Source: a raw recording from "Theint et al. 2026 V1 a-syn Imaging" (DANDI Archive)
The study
Lewy body dementias involve alpha-synuclein aggregates in cortical neurons and impaired visual perception. The authors inject primary visual cortex (V1) of Thy1-jRGECO1a mice with alpha-synuclein pre-formed fibrils, which seed aggregates, or a control solution, and image the awake mice through a cranial window over the following months.

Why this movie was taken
It is one of many two-photon recordings made with a black screen or drifting gratings. This is mouse 932, awake and head-fixed, 5 months after injection, black screen, no visual stimulus; the file does not say whether it got fibrils or control. Upper layers of V1, depth not given. Left panel: jRGECO1a fluorescence, brighter when neurons and their processes fire; it does not report aggregates. Right panel: same field, dF/F against each pixel's 30th percentile in this clip, black 0% to white +75%; faint flickering grain is photon noise. The clip is 59.6 s (150 frames, 0.4 s apart), an excerpt of raw frames 534-1133 of 3000 at 10 Hz, 4 averaged per frame, so fast events are blurred. Smoothed and rigidly aligned; depth motion and bleaching are uncorrected. Pixels 1.1 µm; the picture may be rotated or mirrored.

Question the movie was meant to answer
What spontaneous activity do V1 neurons show without visual stimulation, for comparison between fibril-injected and control mice?

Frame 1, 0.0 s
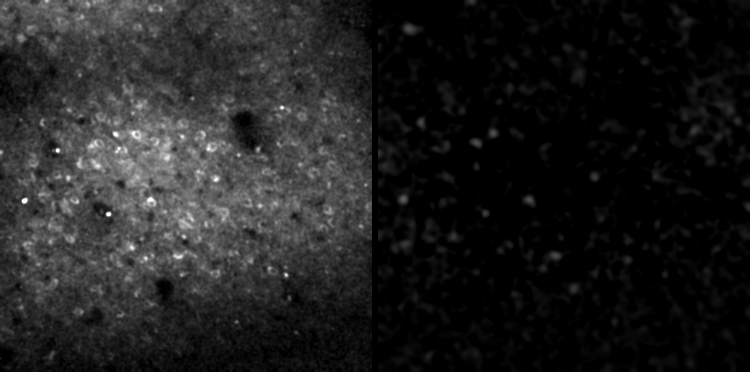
The upper layers of V1 hold a dense network of excitatory pyramidal neurons, and here they are nearly quiet, with only a scattering of cells modestly above baseline. Thy1 drives jRGECO1a mainly in pyramidal cells (PMC6181368). Many somata appear as rings because the sensor fills the cytoplasm but is largely kept out of the nucleus, while the haze between them is neuropil, the tangle of dendrites and axons. The larger dark gaps are probably blood vessels, which lack sensor and shadow the tissue below. A few compact, very bright spots barely register in dF/F, so they are probably not firing now; sensor trapped in lysosomes, reported in Thy1-jRGECO1a mice (PMC6181368), or autofluorescent lipofuscin could explain them.

When a neuron spikes, voltage-gated channels admit calcium, which binds jRGECO1a and brightens it; pumps then clear the calcium and the signal halves within a few hundred milliseconds (110-180 ms in these mouse lines, PMC6181368; 390 ms after viral expression, PMC4846379). With a black screen, firing should come mostly from recurrent cortical input, thalamus and arousal or movement signals. The recording asks how that internally driven activity looks, since alpha-synuclein aggregates might alter excitability or synapses. At this moment, the weak, separate soma-sized signals suggest sparse firing or decaying earlier transients, with no coordinated population event. One frame cannot reveal which treatment this mouse received.

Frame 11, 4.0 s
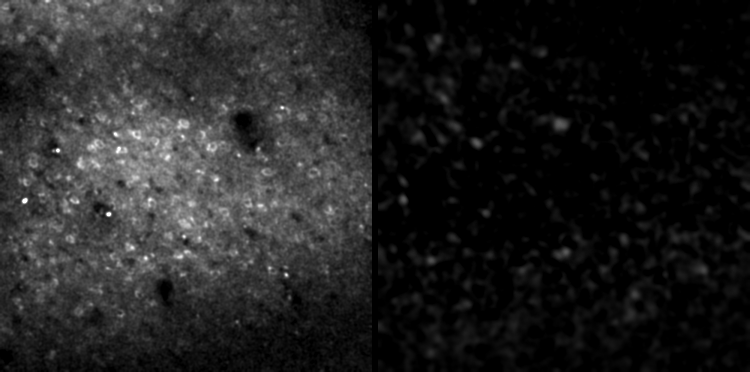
The pyramidal neurons stay sparsely active, and the set of cells above baseline changes from moment to moment without building into a sustained population event. The clearest rises come at 2.8 s, when a few separate, soma-sized signals brighten. Two have largely faded by 3.2 s, while another near the edge of the field persists. At 3.6 s two other cells are up and are gone a frame later, and by 4.0 s a different soma, beside the large vessel-like gap, is brighter in both raw fluorescence and dF/F. Brief, isolated spiking would fit this turnover, with scattered cells reaching threshold separately under recurrent and arousal-related input.

A signal that lasts a single frame is what one spike or a short burst should leave, because jRGECO1a in these mice loses half its signal in under 0.2 s (PMC6181368). The imaged plane is nearly steady over these seconds, so depth motion is not needed to explain the turnover, although the weakest signals stay close to photon noise. The faint field-wide lift at 3.2 s, about 5%, is gone by 4.0 s; it could be synchronous neuropil input but is too small to be sure.

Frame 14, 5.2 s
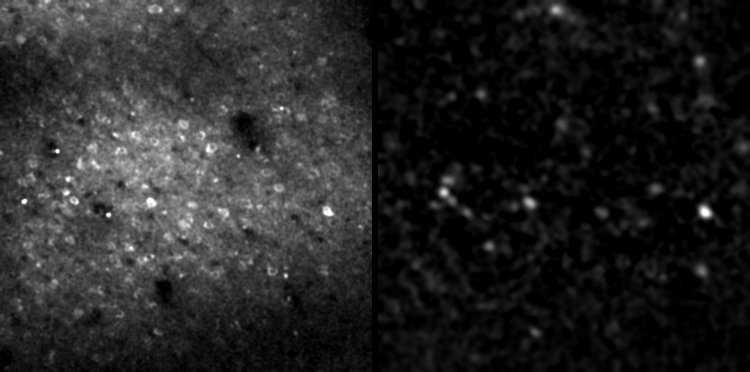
The pyramidal network fires a brief cluster of stronger transients, and different neurons carry it from moment to moment. One soma near the middle of the field jumps by 4.4 s, remains bright at 4.8 s and has fallen to about a third by 5.2 s, as expected when a short burst lets calcium in and pumps remove it. A soma beside the large vessel-like gap flares at 4.8 s alone and is back near baseline at 5.2 s, a single short burst. Meanwhile a second soma toward the centre keeps brightening from 4.8 to 5.2 s, and a third on the far side rises abruptly at 5.2 s. A close group of small signals, probably neighbouring somata or a shared process, also passes its peak from one member to the next.

The whole field brightens by about 14% at 4.4 s, and this subsides over the next two frames. The imaged plane shifts slightly at 4.4 s and is still shifted at 4.8 s, when more than half of the haze has gone. Motion may therefore add to the onset, and to the first soma's jump, but a drop in synchronous neuropil input is the simpler reading of the decline. Shared input could have raised excitability and pushed a few cells past threshold; the staggered onsets alone do not show one neuron driving another.

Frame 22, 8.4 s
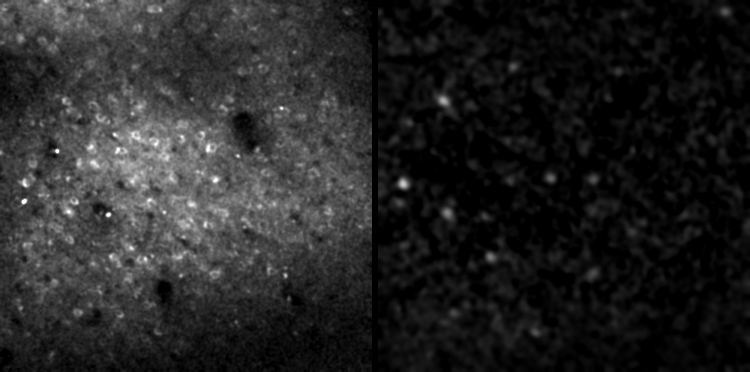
The neurons fire a second, stronger cluster of transients centred on 6.4 to 7.2 s, then the network returns to weak, scattered activity by 8.4 s. The far-side soma from the last note peaks at 5.6 s and is nearly back to baseline by 6.4 s, when four other somata are bright. Two of them, one near the middle of the field and one at its edge, strengthen at 6.8 s, stay up at 7.2 s and are faint by 8.0 s. Holding a plateau for two frames needs repeated spikes, because the sensor would otherwise lose most of its signal within one. A third fades over three frames after 6.4 s. The fourth is the strongest at 6.4 s and has lost about three quarters of its rise by 6.8 s, the course of a single short burst.

Shared arousal or recurrent drive could explain four cells rising together, but most visible neurons do not join, and the imaged plane holds steady, so the four are credible bursts. The diffuse haze returns at 8.0 s without strong somatic firing, which weakens its link to the bursts. By 8.4 s different cells, mostly on the opposite side, are modestly active.

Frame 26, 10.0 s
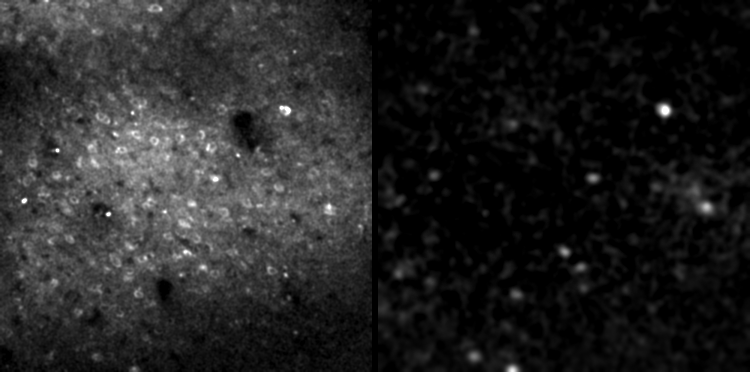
The pyramidal network goes through a strong shared event at 9.6 s, with several neurons firing inside neuropil that brightens across the whole field by about a sixth. The soma beside the large vessel-like gap is the clearest: it rises weakly at 9.2 s, peaks at 9.6 s and is still strong at 10.0 s, as expected if a burst or repeated spikes let calcium in faster than pumps remove it. Two well-separated somata, one below that gap and one on the far side, flare at 9.6 s and fall to a third or less by 10.0 s, the course of single short bursts. Cells near the middle of the field and at its edge stay raised over both frames.

The imaged plane is the same before, during and after 9.6 s, and the compact non-firing spots keep their brightness, so neither motion nor a lighting change explains the rise. Synchronous recurrent or arousal-related input probably reached most of the visible network and pushed a small part of it past threshold. By 10.0 s the haze has gone, but near one edge a local patch of neuropil stays raised and a soma within it brightens.

The equally broad picture at 8.8 s is different: normally steady compact spots vanish and return by 9.2 s, which fits a brief depth shift rather than firing.

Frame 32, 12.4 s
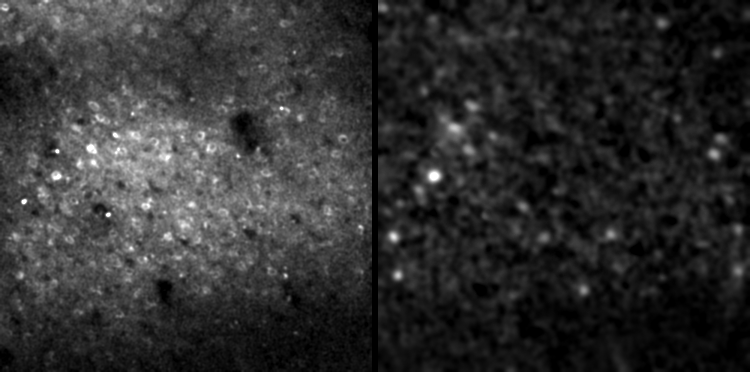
The pyramidal network falls almost silent, then a local group of neighbouring cells fires, followed by wider activity. The soma beside the large vessel-like gap dims from 10.0 s to faint by 10.8 s as its calcium is cleared, and the local neuropil signal fades too. At 10.8 and 11.2 s even the haze is low, suggesting that shared synaptic drive has dropped.

Two neighbouring somata rise at 11.6 s. At 12.0 s one strengthens and more cells around it join, within brighter neuropil; by 12.4 s these are fading while a nearby soma fires strongly and several scattered cells brighten. Common local input or recurrent excitation could explain this spread, but the order alone does not show which.

The field-wide lift of about 10% lasts two frames, while the compact spots keep their brightness and the imaged plane stays where it was, so synchronous neuropil input is the likely cause.

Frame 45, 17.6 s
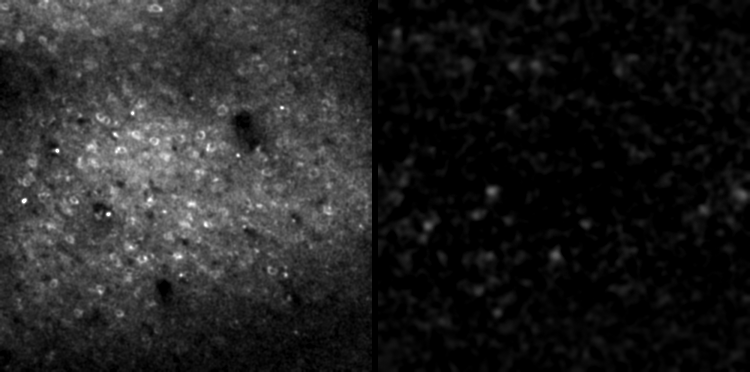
The pyramidal network alternates between near-silence and brief firing by small, changing groups. After the 12.4 s activity, a soma bordering the earlier local group fires strongly at 13.2 s and is dimmer but still visible at 14.0 s, consistent with calcium clearing after a burst. At 14.0 s several cells elsewhere brighten while neuropil rises by about 14% across the field. Two of these were also up at 12.4 s and fainter at 13.2 s, so they fired again. The imaged plane does not move at 14.0 s, which makes this another credible shared rise in synaptic input, over within a frame.

At 15.2 s very little fires. Two somata then burst: one is bright at both 15.6 and 16.0 s and still fading at 16.8 s, probably with repeated spikes; the other flares at 16.0 s and falls by about half per frame until it is gone. A third fires at 16.4 s. The imaged plane does shift from 15.6 to 16.4 s, with dark holes where compact spots were, so the weaker neighbours and haze around these bursts are less certain than the bursts themselves. By 17.6 s somata and neuropil are very quiet, with many compact spots and ring-shaped somata sharp, so reduced activity is more likely than loss of focus.

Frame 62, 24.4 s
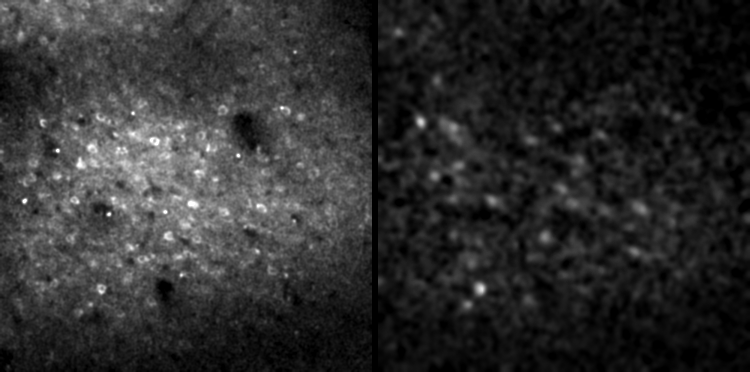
The pyramidal network leaves its quiet spell with small groups of neurons firing in turn, then broader, weaker activity by 24.4 s. A few well-separated somata brighten at 18.8 s within raised neuropil and have faded within one or two frames. Near the middle of the field, one soma rises modestly at 20.0 and 20.4 s; its neighbour peaks at 20.8 s, sags, peaks again at 22.0 s and has faded by 22.8 s. Two peaks on a raised signal mean that renewed spikes replenished calcium while pumps removed it.

Other cells then take over: a soma below this pair fires strongly at 23.2 s beside weaker neighbours, has cleared by 24.0 s, and rises again, less strongly, at 24.4 s. By then, many scattered somata and the surrounding neuropil are modestly raised, with two cells much stronger, so shared recurrent or arousal-related input probably reached much of the network. The imaged plane also shifts slightly in this frame, however, so motion may exaggerate how many cells joined.

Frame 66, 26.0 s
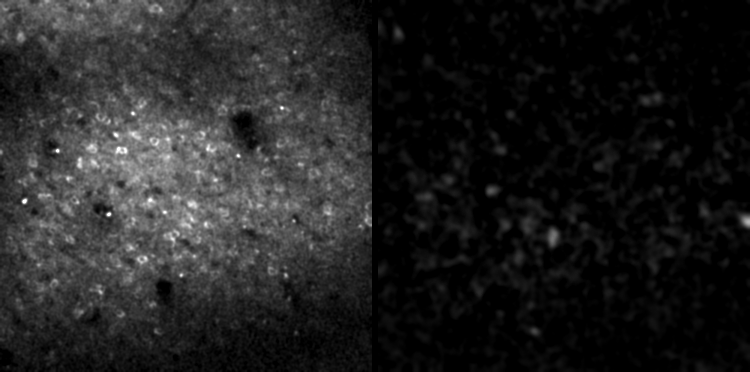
The broader activity of 24.4 s grows at 24.8 s, with a few pyramidal neurons apparently firing strongly, then the network drops back to near-silence by 26.0 s. One of the two strong somata at 24.4 s climbs to the top of the dF/F range, two somata below the large vessel-like gap flare, and neuropil is raised throughout, which a brief shared input could produce. A fourth soma, toward the field's edge, dims over the next two frames, the most convincing calcium clearance here.

The imaged plane is shifted at 24.4 and 24.8 s and has mostly returned by 25.2 s. The strongest soma and one of the pair below the gap also flared at 8.8 s, when the plane shifted the same way, so they probably lie just outside the usual plane and come into view when it moves. The speed of their fall does not decide the matter, since the sensor can lose most of its signal in 0.4 s. The other strong soma from 24.4 s drops at 24.8 s and is up again at 25.2 s, either a second burst or the shift hiding it. As the haze drops, a small central patch, a soma or local neuropil, rises at 25.6 s and narrows at 26.0 s. A new signal at the very edge at 26.0 s cannot be judged from one frame.

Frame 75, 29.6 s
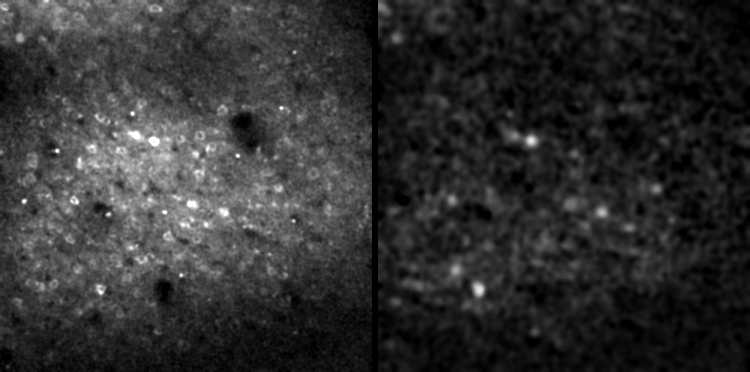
The pyramidal neurons leave near-silence through brief, separate transients, then show broader activity by 29.6 s. Two central somata are weakly raised together at 26.4 s, faint at 27.2 s, and up again at 28.4 s. The stronger one builds from 28.0 s, peaks at 28.4 s and is fading by 28.8 s, as expected when a burst admits calcium that pumps then clear. Their repeated pairing hints at shared input, though two coincidences cannot establish it. A different soma below the large vessel-like gap fires strongly at 27.2 s and is gone by 28.0 s, when a cell at the field's edge flares and then declines over 0.8 s.

At 29.6 s several dispersed somata brighten within raised neuropil, perhaps through recurrent or arousal-related drive. However, normally steady compact spots dim, leaving dark holes in dF/F, and many rings change, so a depth shift probably distorts this frame and the wider recruitment remains uncertain.

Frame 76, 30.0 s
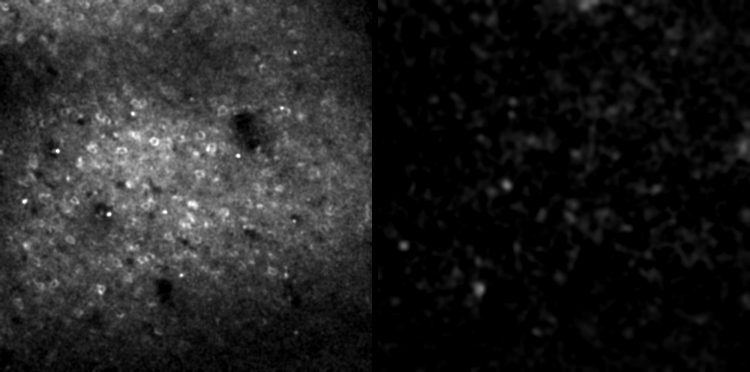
The pyramidal network is nearly silent again, and most of the wider recruitment at 29.6 s has disappeared within one frame. Somatic and neuropil signals fall together while the compact spots return, and one of the two strongest cells changes from a filled profile to a crisp ring with almost no dF/F. A filled profile can mean the plane cut cytoplasm above or below the nucleus, so much of that apparent firing was probably a brief depth shift, although a real drop in shared input could add to the loss.

The other strong soma, in the group farthest from the large vessel-like gap, keeps its place and remains raised at a lower level. This looks like calcium being pumped out, but the imaged plane has not fully returned either, and this same soma flared at 8.8 and 24.8 s, both times when the plane had shifted this way. It more likely lies just outside the usual plane and is fading from view. A different soma near the middle of the field and a small signal toward one side are modestly up, consistent with sparse, independent firing but not yet confirmed.

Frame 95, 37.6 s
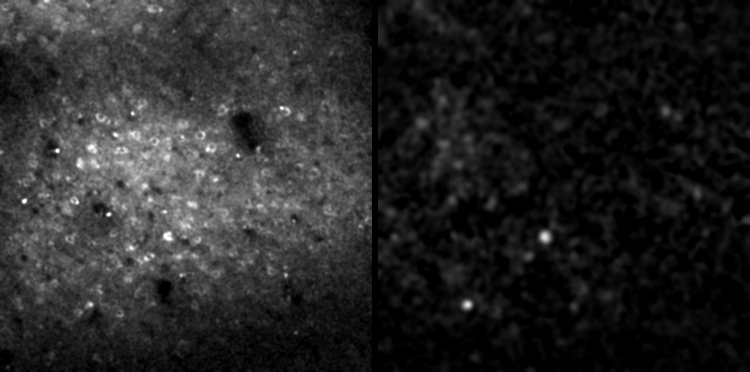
The pyramidal network stays sparse as the firing cells change, falls nearly silent at 35.2 s, then restarts with a few strong transients. Near the middle of the field, one soma fires at 31.2 s, is nearly clear by 32.0 s and rises weakly again at 32.4 s, beside a neighbour that stays modestly raised; a third, equally clear at 31.2 s, is gone by 32.0 s. The soma left glowing at 30.0 s darkens by 31.2 s as the imaged plane settles. Two adjacent somata beside the large vessel-like gap light up at 33.2 s; the stronger dims over the next two frames and is gone by 34.4 s, a clean calcium clearance. Otherwise weak scattered cells and slightly raised haze suggest modest input at 33.6 s.

After the silence, one soma builds from 36.0 s, peaks at 36.4 s and has cleared by 37.2 s. Another, farther from the vessel-like gap, rises alongside it, is nearly clear at 37.2 s and fires again, harder, at 37.6 s, when a third joins. Even the haze is at a minimum at 37.2 s; a frame later neuropil and somata rise in one local patch while the imaged plane holds still, perhaps through shared local input.

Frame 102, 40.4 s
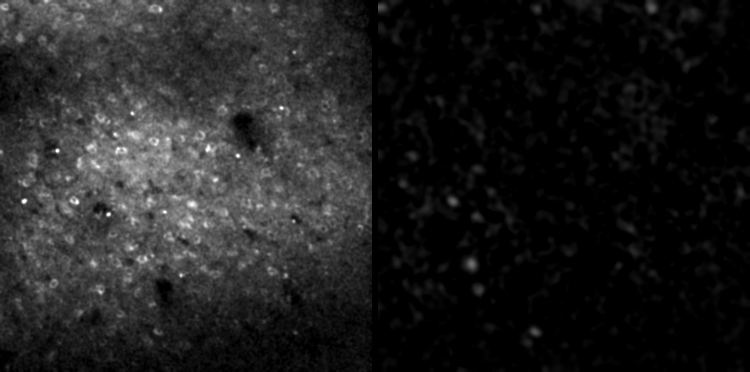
The strongest pyramidal neurons finish their bursts and the network falls almost silent by 39.2 s, then weak, scattered firing returns. The two strong somata at 37.6 s decline in place: the one farther from the large vessel-like gap dims stepwise, while the other stays strong at 38.0 s before becoming faint at 38.4 s. Both are gone by 39.2 s. This shared decay supports real bursts followed by calcium clearance, with the second perhaps sustained by further spikes. Another soma, below the vessel-like gap, rises modestly at 38.4 s.

The field-wide lift at 39.6 s vanishes within one frame and coincides with a shift of the imaged plane, which is almost undone by 40.0 s, so motion probably contributes to much of it. The compact non-firing spots do not brighten, so a change in lighting is unlikely. Two neighbouring somata raised then are dark at 40.0 s and return at 40.4 s, which fits either separate firing or the shift. Better evidence of activity comes from an edge soma that is strong at 40.0 s and dimmer in place at 40.4 s, and from a cell near the opposite edge that stays modestly raised from 39.6 s.

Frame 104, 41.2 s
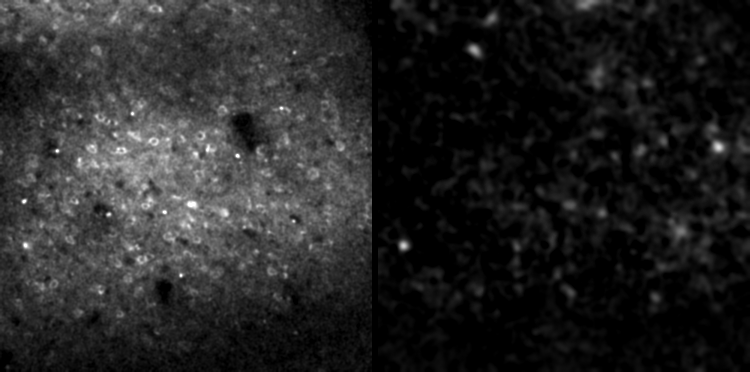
The field brightens for one frame at 40.8 s, largely because the imaged plane shifts, then different pyramidal neurons carry real, sparse activity at 41.2 s. Two somata stand out at 40.8 s, one in the group below the central cluster and one near the middle of the field. Both flared together at 24.8 and 29.6 s, and the first also at 8.8 s, on each occasion with the plane displaced in the same direction. They probably lie just outside the usual plane, and their dimming at 41.2 s follows the plane's return as closely as it would follow calcium clearance. Firing may add to their brightness, but it cannot be separated here.

The compact spots that drop out as dark holes in dF/F at 40.8 s belong to the same shift, so the field-wide lift is weak evidence of synchronous input. By 41.2 s, three widely separated somata brighten instead, with modestly raised neuropil mainly on the vessel side. Regional synaptic input could explain that haze, but the new cells need a visible decay before they count as bursts.

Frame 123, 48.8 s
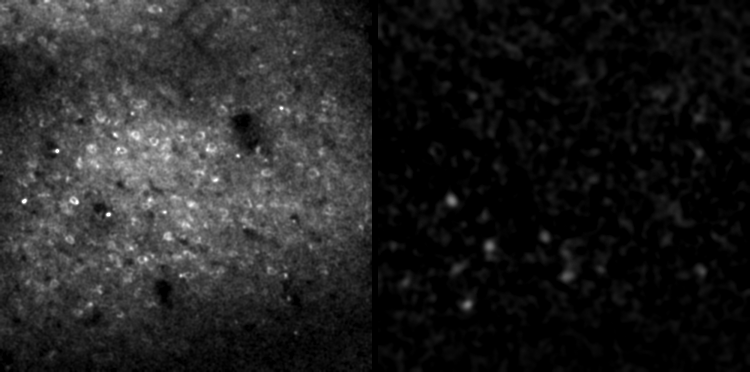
The pyramidal network fires several brief, mostly separate sets of transients, falls silent at 48.0 to 48.4 s, and restarts in a small group by 48.8 s. The three somata bright at 41.2 s dim at 41.6 s and are dark by 42.4 s, the decay that real bursts should show, while two others on the vessel side fire at 41.6 s. After weak local neuropil activity at 43.6 s, two somata near the central cluster rise from 44.4 s and are bright at 44.8 s, joined by one beyond the large vessel-like gap.

A soma just above that gap is raised at 44.8 s, fires the strongest transient of these seconds at 45.2 s, and then repeats smaller ones until 47.6 s, so it spiked repeatedly. By 46.4 s different cells lead. The strongest, below the central cluster, has cleared by 47.2 s and gives a weaker second transient at 47.6 s; another beyond the gap fades over the same frames.

Neuropil reaches a minimum at 48.0 s, about a tenth below its usual level, so shared input has dropped along with firing. At 48.8 s activity sits on the opposite side, including a ring-shaped soma that was up at 46.4 s and back at baseline at 47.6 s. The imaged plane is steady, so local input probably favours this group.

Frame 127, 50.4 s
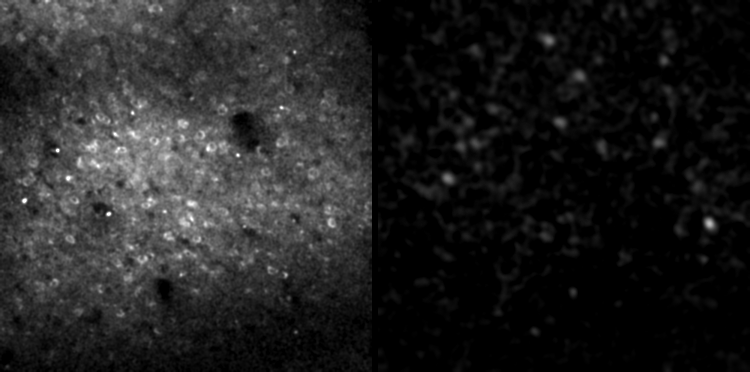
The pyramidal network goes through one of its clearest shared events, peaking at 49.6 s and subsiding by 50.4 s. The ring-shaped soma from 48.8 s strengthens at 49.2 s, while most of its group drops out, then fades over the next two frames. At 49.6 s two neighbours of it fire strongly, joined by somata at two edges of the field. One neighbour dims in place through 50.0 and 50.4 s, clear calcium removal after a burst. An edge soma also fades more gradually, and a cell between the central cluster and the large vessel-like gap builds from 49.2 s, then declines.

Neuropil starts rising at 49.2 s, peaks about a tenth above its usual level with these cells and recedes over two frames, while the imaged plane hardly moves. That graded course favours synchronous synaptic input, recurrent or arousal-related, though most somata still do not fire strongly. As the event ends, another soma near the edge rises at 50.0 s and strengthens at 50.4 s.

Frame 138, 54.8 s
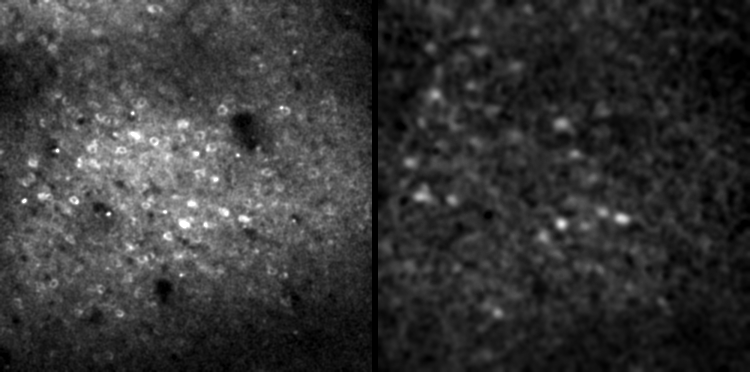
The pyramidal network quiets by 51.2 s, fires a few sustained bursts, then enters a broad rise at 54.8 s. The edge soma that was rising at 50.4 s peaks alone at 50.8 s, when the rest of the field is nearly silent, and has lost most of its signal by 51.2 s, as after a short burst. One soma near the middle of the field fires at 51.6 s, clears most of its calcium by 52.4 s, then fires again at 53.2 s and stays raised at 54.0 s. A second, beyond the large vessel-like gap, is strong from 52.4 to 53.2 s and faint at 54.0 s; a signal that long suggests repeated spikes outpacing calcium removal.

At 54.8 s different somata fire strongly, in a central group and in cells toward one side, while haze rises by about 15% across the field. Shared recurrent or arousal-related input would do this, and many somata brighten in the raw signal. A compact spot becomes a dark hole in dF/F and several rings look filled, so a small depth shift may add some recruitment, but the silent structures change no more than between ordinary frames, so most of the rise is probably real. The new cells still need a visible decay.

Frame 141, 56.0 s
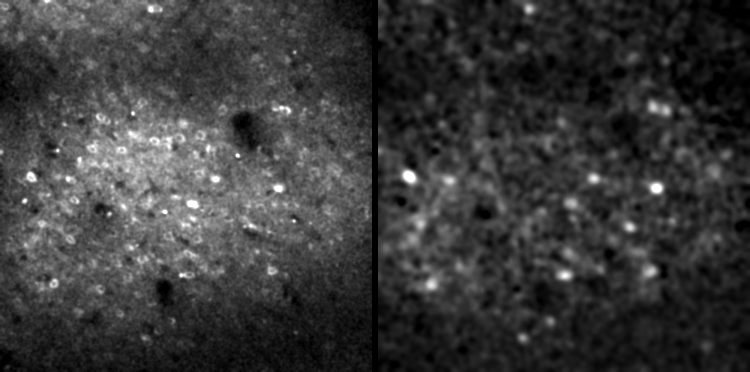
The broad rise at 54.8 s collapses within one frame, a few neurons decay from it, and a different set fires strongly at 56.0 s. Both leading central somata and parts of the group toward one side remain weakly raised in place at 55.2 s, supplying the decay that was missing. At least those cells probably fired. The speed of the collapse is within reach of the sensor, and the imaged plane, if anything, is more displaced at 55.2 s than during the rise, so a shift back cannot be what ended it.

Against the quiet at 55.2 s, two separate somata fire. One was already weakly up and is much reduced by 55.6 s; the other, near the edge, dims in place as its calcium is removed. Faint haze then returns, and at 56.0 s two far-apart somata jump from near-baseline, with weaker cells and neuropil rising across the field. Compact spots show that the plane had already shifted at 55.6 s and stays there, so some weaker cells may be newly in view, but the extra brightness at 56.0 s points to shared recurrent or arousal-related input. The new signals have yet to show a decay.

